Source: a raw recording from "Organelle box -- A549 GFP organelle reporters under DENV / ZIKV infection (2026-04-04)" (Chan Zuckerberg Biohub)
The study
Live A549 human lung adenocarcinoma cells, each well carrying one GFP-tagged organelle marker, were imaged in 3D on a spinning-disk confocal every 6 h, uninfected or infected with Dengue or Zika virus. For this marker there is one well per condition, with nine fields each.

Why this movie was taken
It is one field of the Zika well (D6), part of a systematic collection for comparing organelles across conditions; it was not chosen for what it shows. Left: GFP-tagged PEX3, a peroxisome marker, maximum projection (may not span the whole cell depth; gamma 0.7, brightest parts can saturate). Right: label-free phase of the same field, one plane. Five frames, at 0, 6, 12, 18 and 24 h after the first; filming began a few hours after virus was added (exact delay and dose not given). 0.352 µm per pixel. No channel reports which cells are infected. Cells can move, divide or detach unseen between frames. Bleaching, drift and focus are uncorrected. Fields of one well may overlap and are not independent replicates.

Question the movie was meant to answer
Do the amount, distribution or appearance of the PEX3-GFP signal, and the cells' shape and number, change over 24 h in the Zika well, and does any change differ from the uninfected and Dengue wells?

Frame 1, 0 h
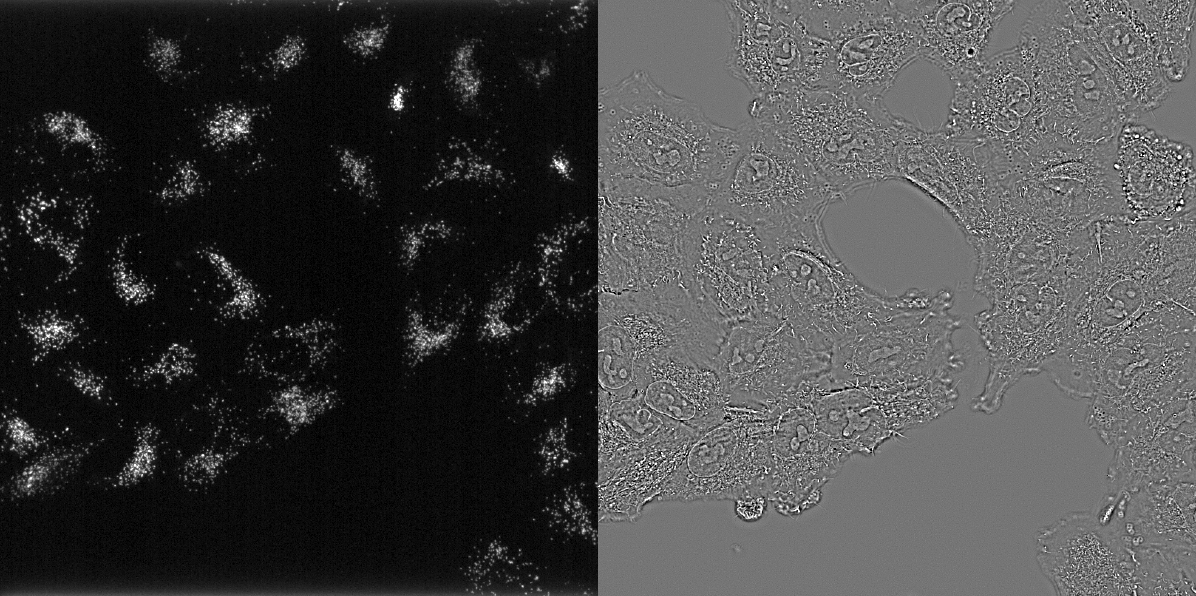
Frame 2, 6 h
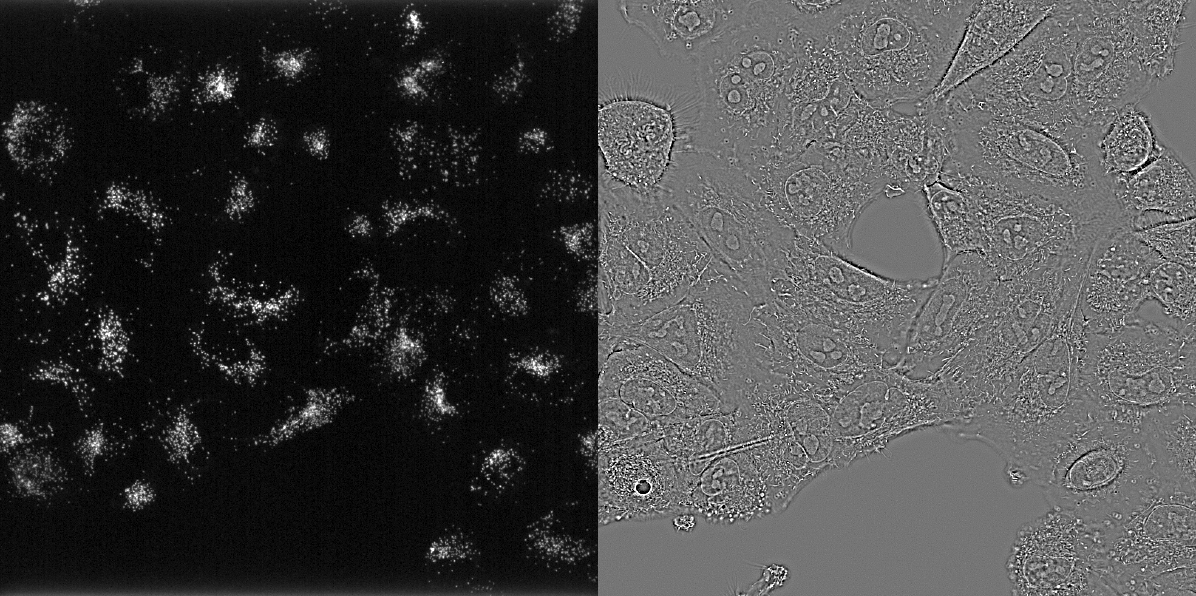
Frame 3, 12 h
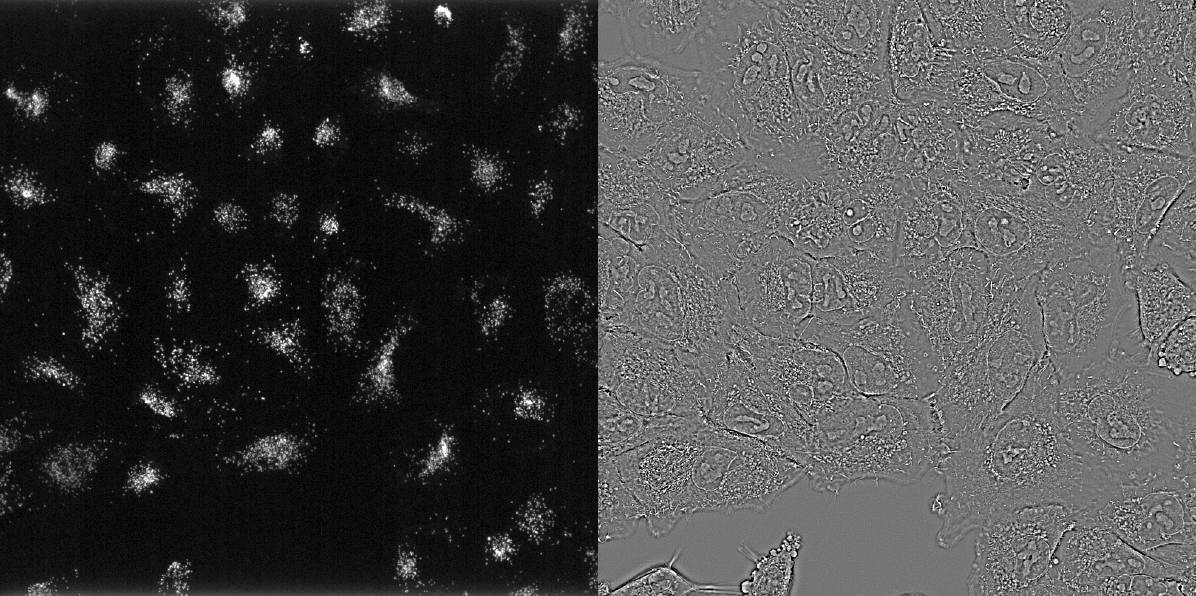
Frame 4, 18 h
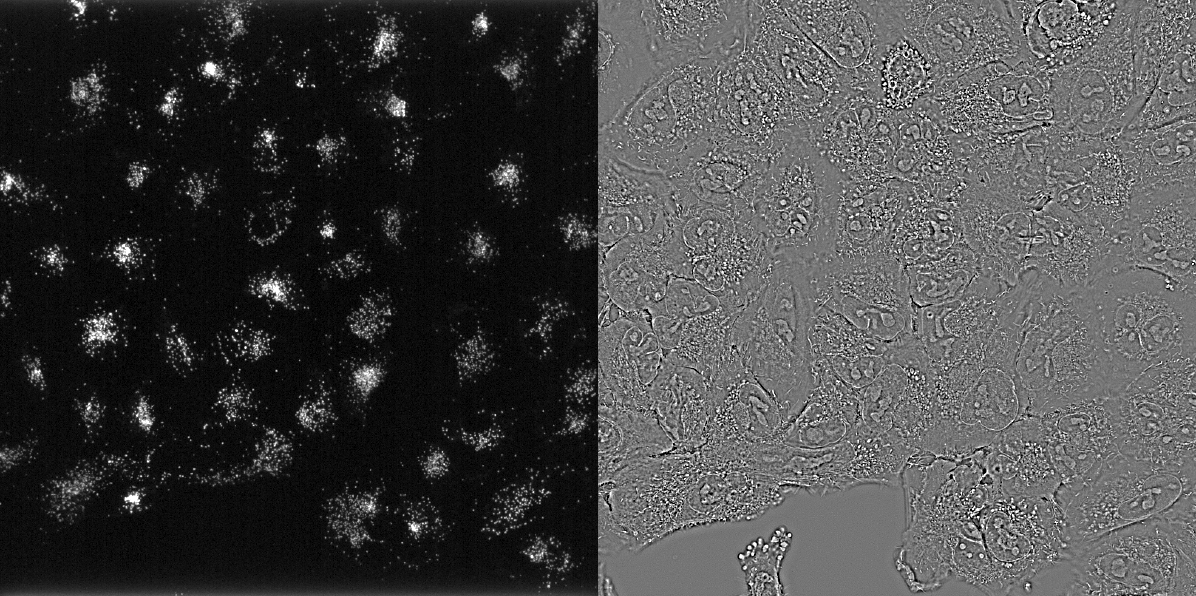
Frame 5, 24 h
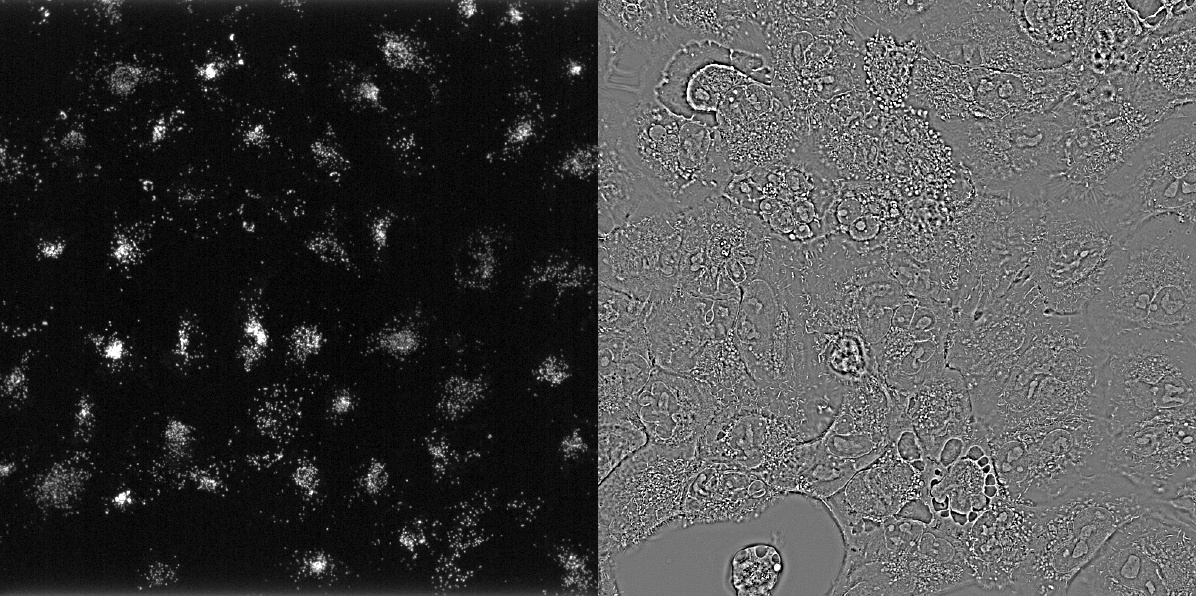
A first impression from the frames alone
Bright PEX3-GFP curls and rings appear among granular cells. At 24 h small, bright, curled or ring-like PEX3-GFP bodies stand apart from the main pools, in an area where ordinary puncta are sparse. At about 3 µm (earlier note) they are too large for single ordinary peroxisomes. They could be peroxisomes clustered around a vesicle, enlarged or import-defective peroxisomal membrane, pexophagic bodies, PEX3 mislocalised to mitochondrial or ER membrane, or autofluorescence in dying cells. Earlier notes found such bright bodies commoner in two Zika fields than in two uninfected or two Dengue fields, but each condition is one well. The frames show the shapes and where they lie; their identity is inference.

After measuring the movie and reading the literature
Bright peroxisome clumps, some ring-shaped, late with Zika
In the last frame, bright clumps of the peroxisome marker, a few shaped like 2–3 µm rings or arcs, stand apart from the usual dots in two of three Zika-well fields, but in our tests the ring shape is not clearly beyond chance clustering of bright dots, and its cause is unknown.

What cannot be shown comes first. No marker tells which cells are infected or dying, there is no untagged control, the z-stack is not available, and each condition is one well. Two tests that a "shell around a dense body" needs did not pass. Jittered dots form about three strict isolated rings per 24 h frame in the two ring-bearing Zika fields; the main field has 7 in the raw image, but only 4 when rebuilt from dots like the null, which is within chance. Ring centres are phase-dense in only 4 of 8, not clearly more than nearby random points (P = 0.06) or nearby puncta (P = 0.15).

What is seen. A549 peroxisomes normally form a pool of sub-micrometre dots beside the nucleus. At 24 h in the main field four rings or arcs, and one smaller curl, stand alone in the upper and upper-central sheet. The best has a dark centre, a wall about ten times brighter at 4 pixels, and nothing beyond 7. They measure 2-3 µm peak to peak, against 0.56-0.69 µm for isolated dots, and peak about four times above the median dot, though the brightest ordinary dots come closer and some pixels saturate.

The firmer finding is the number of isolated bright bodies of any shape. From 0 to 24 h it goes 1 to 8 and 0 to 9 in two Zika fields, 0 to 2 in the third, 0 to 3 in the Dengue field, and from 2 and 4 to none in two uninfected fields. Of 166 shuffled crops scored without labels, 13 looked like rings or curls: 11 from two Zika fields (some duplicates of one object), one uninfected, one Dengue. The scorer had already seen the fields. This is a lead about these six fields, not a Zika effect.

The reader's setting is not supported as a rule: isolated bodies are no more in coarse-textured areas than other peroxisome signal (mean percentile 0.56).

Could the projection make it? Yes, in part: dots at different depths overlaid in a maximum projection can make a ring, and the downscaled, gamma-adjusted, partly saturated display limits brightness claims. It would not by itself make isolated bright bodies rise in some wells and fall in others.

Clumped bright peroxisomes, some perhaps around a round body, are the leading inference at about 40%; chance arrangement is next. The nearest paper opened reports enlarged peroxisomes in hepatitis C infection; Zika is known to deplete peroxisomes, and excess PEX3 clusters them. The record has no paper. Deciding test: blind scoring of z-stacks from all nine fields per well with PMP70, LAMP1, a lipid dye and a viral stain.

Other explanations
1) Chance arrangement, or projection overlap of bright dots at different depths, giving ring shapes: 27%. For: jittered dots give about 3 strict rings per 24 h frame in ZIKV5 and ZIKV1. Against: the raw ZIKV5 count (7) is above the sparse-dot null. This explains shape, not the rise in isolated bright bodies.
2) Swollen or hollow peroxisomal membrane: 15%. For: arcs at 62,116 and 248,226 look nearly continuous; HCV enlarges peroxisomes. Against: others are beaded; the size is far above HCV enlargement.
3) Pexophagic cluster, perhaps favoured by extra PEX3: 13%. For: PEX3 overexpression is reported to cluster ubiquitinated peroxisomes and induce pexophagy (review). Against: the uninfected fields with the same tag lose bright bodies. No autophagy marker; overlaps with the leading reading.
4) Autofluorescence or PEX3 on mitochondria or ER: 5%. Against autofluorescence: background not raised in the granular area (median grey 13 vs 14). No untagged control, so not excluded.
The Zika link itself could be a well-to-well or cell-death difference; not testable with one well per condition and no infection or death marker.

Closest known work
Nearest: PMC10551450 (opened at passages). HCV in Huh-7: peroxisomes larger or tubular, mean volume 0.15 to 0.33-0.35 µm³ by 16 days, fewer per cell. Same: larger peroxisomal structures in flavivirid-infected cells. Differs: virus, cell, endogenous PEX14, days not hours; no ring or curl in passages read.
PMC6678468 (opened at passages): Zika cuts peroxisome number 60-70% at 48 h in astrocytes and lowers PEX3; only structures of 0.001-0.05 µm³ were counted, so bodies this size would be left out.
PMC8874546 (opened at passages): Zika capsid lowers peroxisome abundance in A549; no rings in passages read.
PMC12238565 (opened at passages): high Pex3 in yeast clusters peroxisomes surrounded by lipid droplets; opposite geometry, no virus.
PMC8147788 (review, opened at passages): PEX3 overexpression clusters peroxisomes and induces pexophagy; its primary source (Yamashita 2014) not opened.
PMC7344225 (not opened): review of mammalian peroxisome contacts.
Left as new, if real: late isolated bright PEX3-GFP clumps in Zika-exposed A549 cells.

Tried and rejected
Loose ring filters gave about 24-61 hits per frame in every well and many hits in pools: rejected. In the a check jitter test ZIKV5 rebuilt 35 vs null 22.0 (max 28), ZIKV1 34 vs 22.8 (max 33), DENV8 31 vs 19.1 (max 25), ZIKV8 24 vs 23.4, uninfected 10 vs 17.2 and 23 vs 25.7; this favoured ZIKV5, ZIKV1 and also Dengue, but is dominated by pools. The strict filter's first null was mis-calibrated and replaced by a check. Dense-core claim tested against controls and not supported. Bodies-in-granular-cells claim not supported. A check gave no output and was rerun as a check. Tracing the main rings back to 18 h failed: the region then shows dots circling a nucleus-sized area, no small rings, and cells cannot be followed over 6 h. No searches were left for the primary PEX3-pexophagy paper.

